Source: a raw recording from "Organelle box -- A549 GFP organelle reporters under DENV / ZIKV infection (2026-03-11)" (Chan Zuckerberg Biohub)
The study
Live A549 human lung adenocarcinoma cells, each well carrying one GFP-tagged organelle marker, were imaged in 3D every 6 hours on a spinning-disk confocal, in two uninfected wells and in wells given Dengue or Zika virus. The collection allows organelle markers to be compared across these conditions; nobody chose this field for what it shows, and it may be uneventful.

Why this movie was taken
It is one uninfected control field (well A4) for RPL36, a marker for ribosomes. Left panel: GFP-RPL36, the archive's maximum projection, which may not span the cells' whole depth; shown with gamma 0.7 and fixed contrast, so the brightest parts can saturate. Right panel: label-free phase of the same field, one plane, reconstructed from brightfield. There are only 4 frames, at 0, 6, 12 and 18 h after the first; cells can move, divide or detach unseen in between. Scale 0.353 µm per pixel; no scale bar or clock is visible in the frames supplied. No correction for bleaching, drift or focus was added. Fields of one well may overlap and are not independent replicates.

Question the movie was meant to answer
Without virus, how do the RPL36 signal's distribution and brightness, and the cells' number, shape and position, compare across the four time points?

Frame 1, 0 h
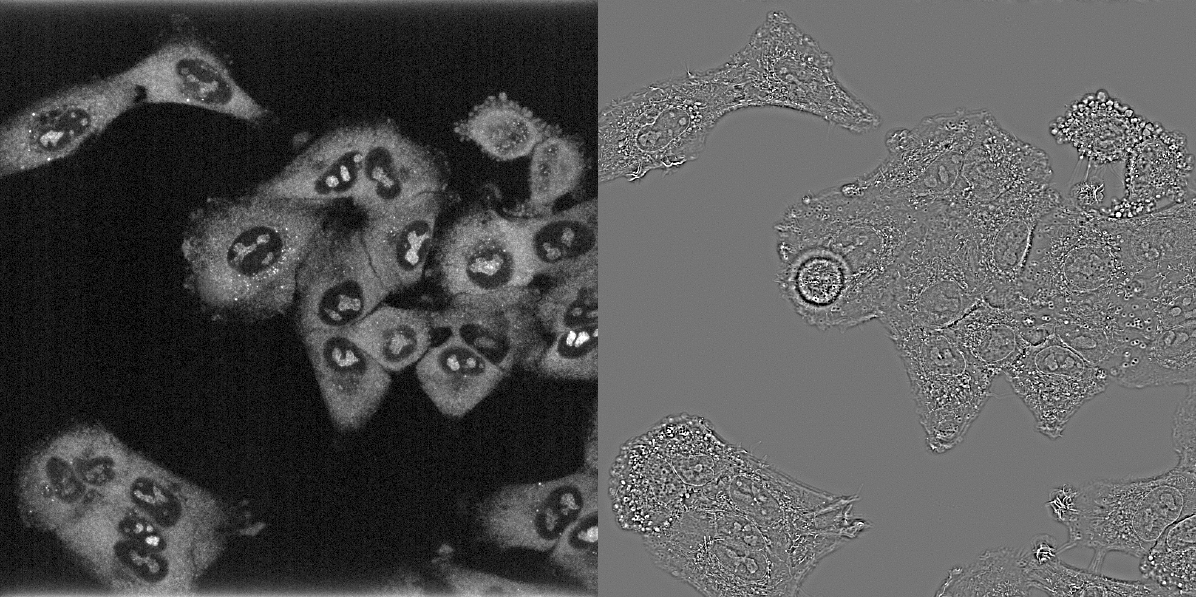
These A549 lung carcinoma cells are making ribosomes, and GFP-RPL36 marks both where the large subunit is assembled and where it works. RPL36 is known to be translated in the cytoplasm, imported into the nucleus and built into pre-60S particles around new rRNA in the nucleolus; in yeast its counterpart L36 joins among the earliest, probably co-transcriptionally [PMC11353139]. Those particles then cross the nucleoplasm and leave through nuclear pores to join the translating pool. The tag cannot separate free protein, precursors and mature ribosomes. Without virus, this well shows how much that distribution, and the cells themselves, vary over 18 h.

At the start most cells look like active ribosome producers: one to several bright, often lobed nucleoli sit in dark nucleoplasm, surrounded by a cytoplasm filled with signal. The dark nucleoplasm fits a small transit pool beside the large cytoplasmic stock. Nucleolar brightness and shape differ between neighbours, so cells probably differ in output or expression. Some hold perinuclear puncta, possibly lysosomes or tag aggregates.

The cells form spread, epithelial-like islands with open space to grow into. Two adjoining cells at the main island's edge are compact, bright and covered in blebs, and their nuclei hold almost as much RPL36 as their cytoplasm, with hardly any nucleolus. Such a matched pair is probably two daughters just out of mitosis, before nucleoli and nuclear exclusion are rebuilt, although stress could also cause blebbing. A round body about 17 µm wide lies over another cell in phase and coincides with a blurred RPL36 glow about twice as bright as that cell's cytoplasm. It is therefore probably a GFP-positive cell, mitotic or loosely attached, standing partly above the imaged depth.

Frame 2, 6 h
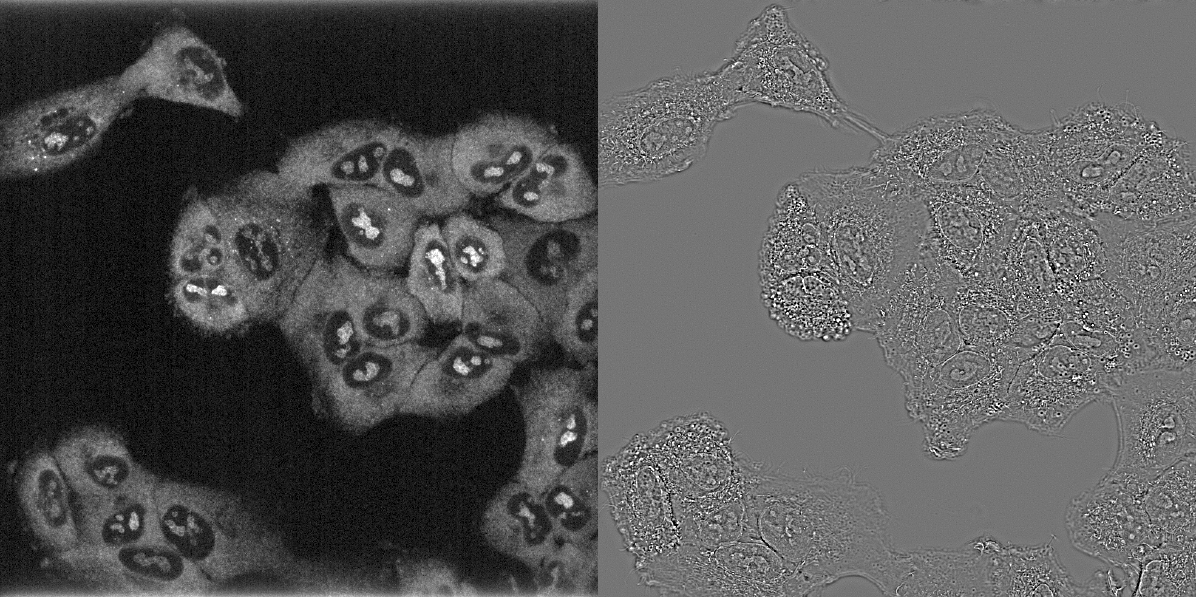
The uninfected cells keep growing: the islands gain cells while ribosome assembly continues, with RPL36 still bright in nucleoli, low in nucleoplasm and abundant in cytoplasm.

The blebbed pair at the island's edge has flattened, joined its neighbours and gained sharp nucleoli in dark nucleoplasm, which strengthens the reading that these are daughters entering interphase. Nucleoli are known to disassemble in mitosis and to re-form from telophase into early G1 [PMC7957619]. Where the round body sat, two small, granular cells now press against the spread edge cell. One has a strong nucleolus that reaches the display ceiling; the other has a lobed nucleus with much weaker nucleoli. The round body was probably a mitotic cell that has since divided, although a loose cell settling or migration is possible.

Inside the island, two compact cells with bright nucleoli now lie near where one cell was, again suggesting an unseen division. Their brighter signal may reflect thicker, less spread cells as much as higher output.

Neighbours have spread and sealed the notch along the lower margin, and cells on one side of the lower group now contact the island. One of the upper pair has extended a thin process whose tip meets the island's edge in phase, so a first contact has probably been made ahead of the cell body. The process carries little visible RPL36, which fits a thin extension holding few ribosomes.

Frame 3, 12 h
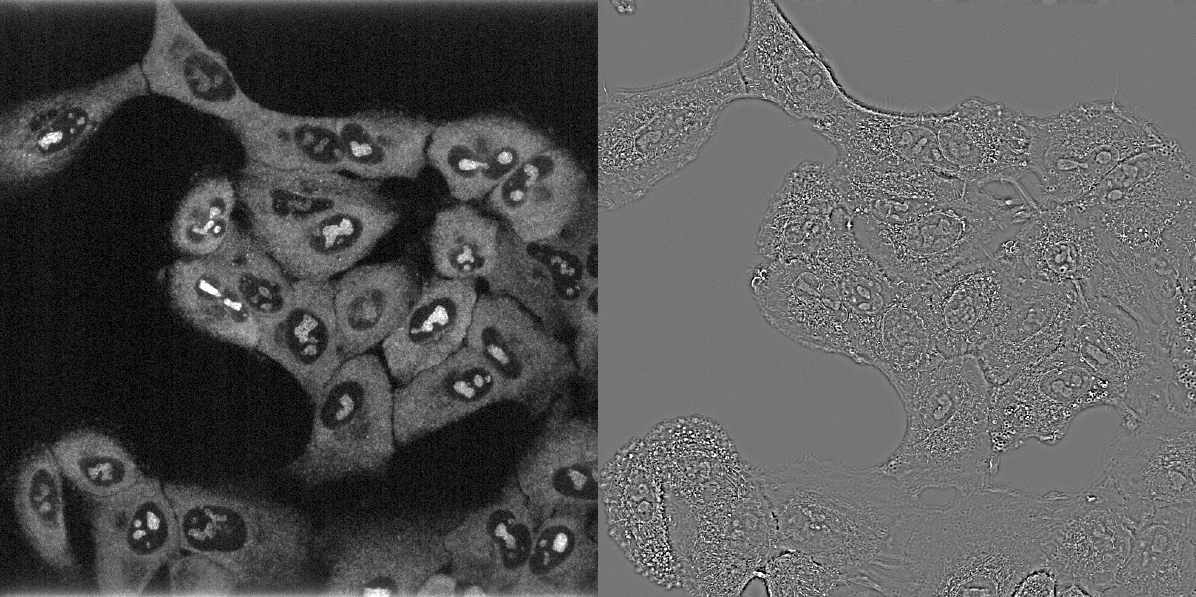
The uninfected cells are now rearranging more than multiplying, and the islands are linking into one sheet. The junction begun by the thin process has become a broad cytoplasmic bridge. The upper cell's nucleus has shifted only about 4 µm and the cell still touches its partner, whereas the nuclei of the island's upper cells have moved roughly 16 µm toward it. The gap therefore closed mainly because island cells advanced along or were pulled to the contact, while the upper cell elongated. Below, phase shows thin lamellae joining the main island to the lower cells.

Inside the island, neighbours pull apart as they spread. The three clustered nuclei near the lower margin are now well separated, and GFP-poor gaps have opened, although thin lamellae in phase cross some of them. The compact pair has separated too. One probable daughter has enlarged yet kept an intense nucleolus, so thickness alone no longer explains its brightness; higher assembly or tag expression may contribute.

One division may have happened unseen. Where the spread edge cell had a single dim nucleus with broken-up nucleoli, two similarly dim nuclei now lie about 35 µm apart, though migration or overlap could also place them there. The granular edge pair has spread in turn, and both cells now have strong nucleoli, the brighter one clipped by the display. Elsewhere RPL36 keeps its distribution, suggesting that ribosome production continues through this movement.

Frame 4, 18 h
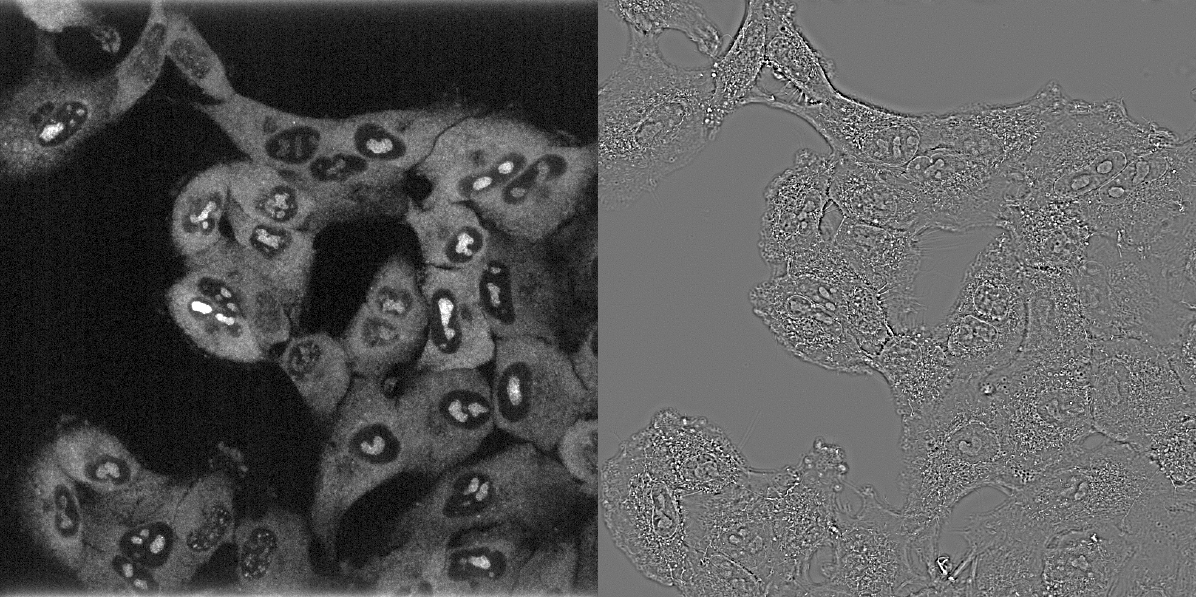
Several uninfected cells have probably divided since 12 h and are rebuilding their nucleoli. In the lower group, two neighbouring nuclei with many small RPL36 foci lie near where one large nucleus was. The upper bridging cell appears replaced by two narrow cells with faint nucleoli, and the weakly contrasted central cell by a close pair of dim nuclei. Nucleoli are known to start re-forming in telophase and to mature through early G1 [PMC7957619], and small ones commonly merge afterwards, which fits this pattern, although migration or a binucleate cell could also give close pairs. Near the island's left edge, two more dim nuclei may be daughters of a cell that had a large nucleolus.

Above the centre, the cell with a bright nucleolus also appears replaced by two compact cells lying side by side. Their nucleoli are already bright but carry small extra foci, so these may be daughters further along in rebuilding. The dimmer nucleus that lay beside it probably now sits against the island's upper row.

The sheet is also remodelling: where the bright-nucleolus cell and its neighbours met, a gap of nearly 400 µm² has opened, and fine fibres in phase still cross its margins. Such fibres fit cells that rounded or retracted while held to the substrate. At the same time cells below have nearly filled the opening between island and lower group, so joining and tearing proceed together.

Established interphase cells, including the very bright edge cell, keep strong nucleoli and cytoplasmic RPL36. Healthy controls thus also produce faint, fragmented nucleoli, which should not be read as a viral effect alone.

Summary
RPL36 enters the nucleus after translation, joins pre-60S particles in nucleoli and returns to the cytoplasm in large ribosomal subunits. Throughout this uninfected control, most interphase cells keep that distribution: strong nucleoli, dark nucleoplasm and filled cytoplasm. At 0 h the cells form separate islands with room to grow. By 6 h a blebbed edge pair has spread and gained nucleolar contrast, probably after mitosis, and two small cells occupy the place of a round, GFP-positive body. A thin process from an upper cell touches the island. By 12 h neighbours have moved apart, that contact has become a broad bridge mainly because island cells moved toward it, and thin lamellae reach the lower cells. By 18 h the lower, left and central regions and the upper bridge contain dim or fragmented nucleoli, often in close pairs, and a further compact pair lies above the centre, suggesting several recent divisions. Meanwhile a large gap opens inside the sheet while cells nearly close the opening below it. Growth and ribosome assembly thus continue as adhesion is rearranged, although no mitosis was caught directly.

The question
The movie answers this partly. All four frames show RPL36 in nucleoli and cytoplasm, with low nucleoplasmic signal in most cells. Median signal within cells falls gradually, by about 14% over 18 h; two other uninfected fields, one from the second well, fall by about 10%, so bleaching or spreading could account for it. Brightness varies far more between neighbouring nucleoli, several of which are clipped by the display. Dim, fragmented nucleoli are commonest at 18 h, and one edge cell is very bright from 6 h onward. Counted by eye, nuclei rise from about 24 to about 33, and cell-free area shrinks from about 47% to 29% of the field, but cells also cross the field border. Cells spread and join from 0 to 12 h, then narrow or compact cells appear at 18 h. Saturation, cell thickness, uncorrected bleaching and focus, and so few fields prevent a firm intensity trend or an estimate of well-to-well variation.

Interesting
First, at 18 h neighbouring lower nuclei contain many small RPL36 foci where one large nucleus lay at 12 h. They may be sister cells rebuilding nucleoli in early G1. I am moderately confident; minute-scale imaging with a DNA label and fibrillarin could exclude migration or nucleolar stress.

Second, the two edge cells that are probably sisters differ at 6 h, one with nucleoli about half as bright as the other's, yet both have bright nucleoli at 12 and 18 h. They may share high tag expression or ribosome output and rebuild nucleoli at different rates. Confidence is low because identities are inferred and the brighter nucleolus is clipped. Lineage tracking, unsaturated 3D intensity and nascent-rRNA labelling would separate these explanations.

Third, bright cytoplasmic RPL36 puncta are as common at 6 h as at 0 h, then fall to less than half that density by 12 and 18 h. Two other uninfected fields also lose puncta, so this is not peculiar to this field. Cells may be clearing lysosomal material or aggregates, perhaps after handling stress. Confidence is low, since bleaching, focus or cell replacement could contribute. LysoTracker, lysosomal inhibition and untagged RPL36 staining would test this.

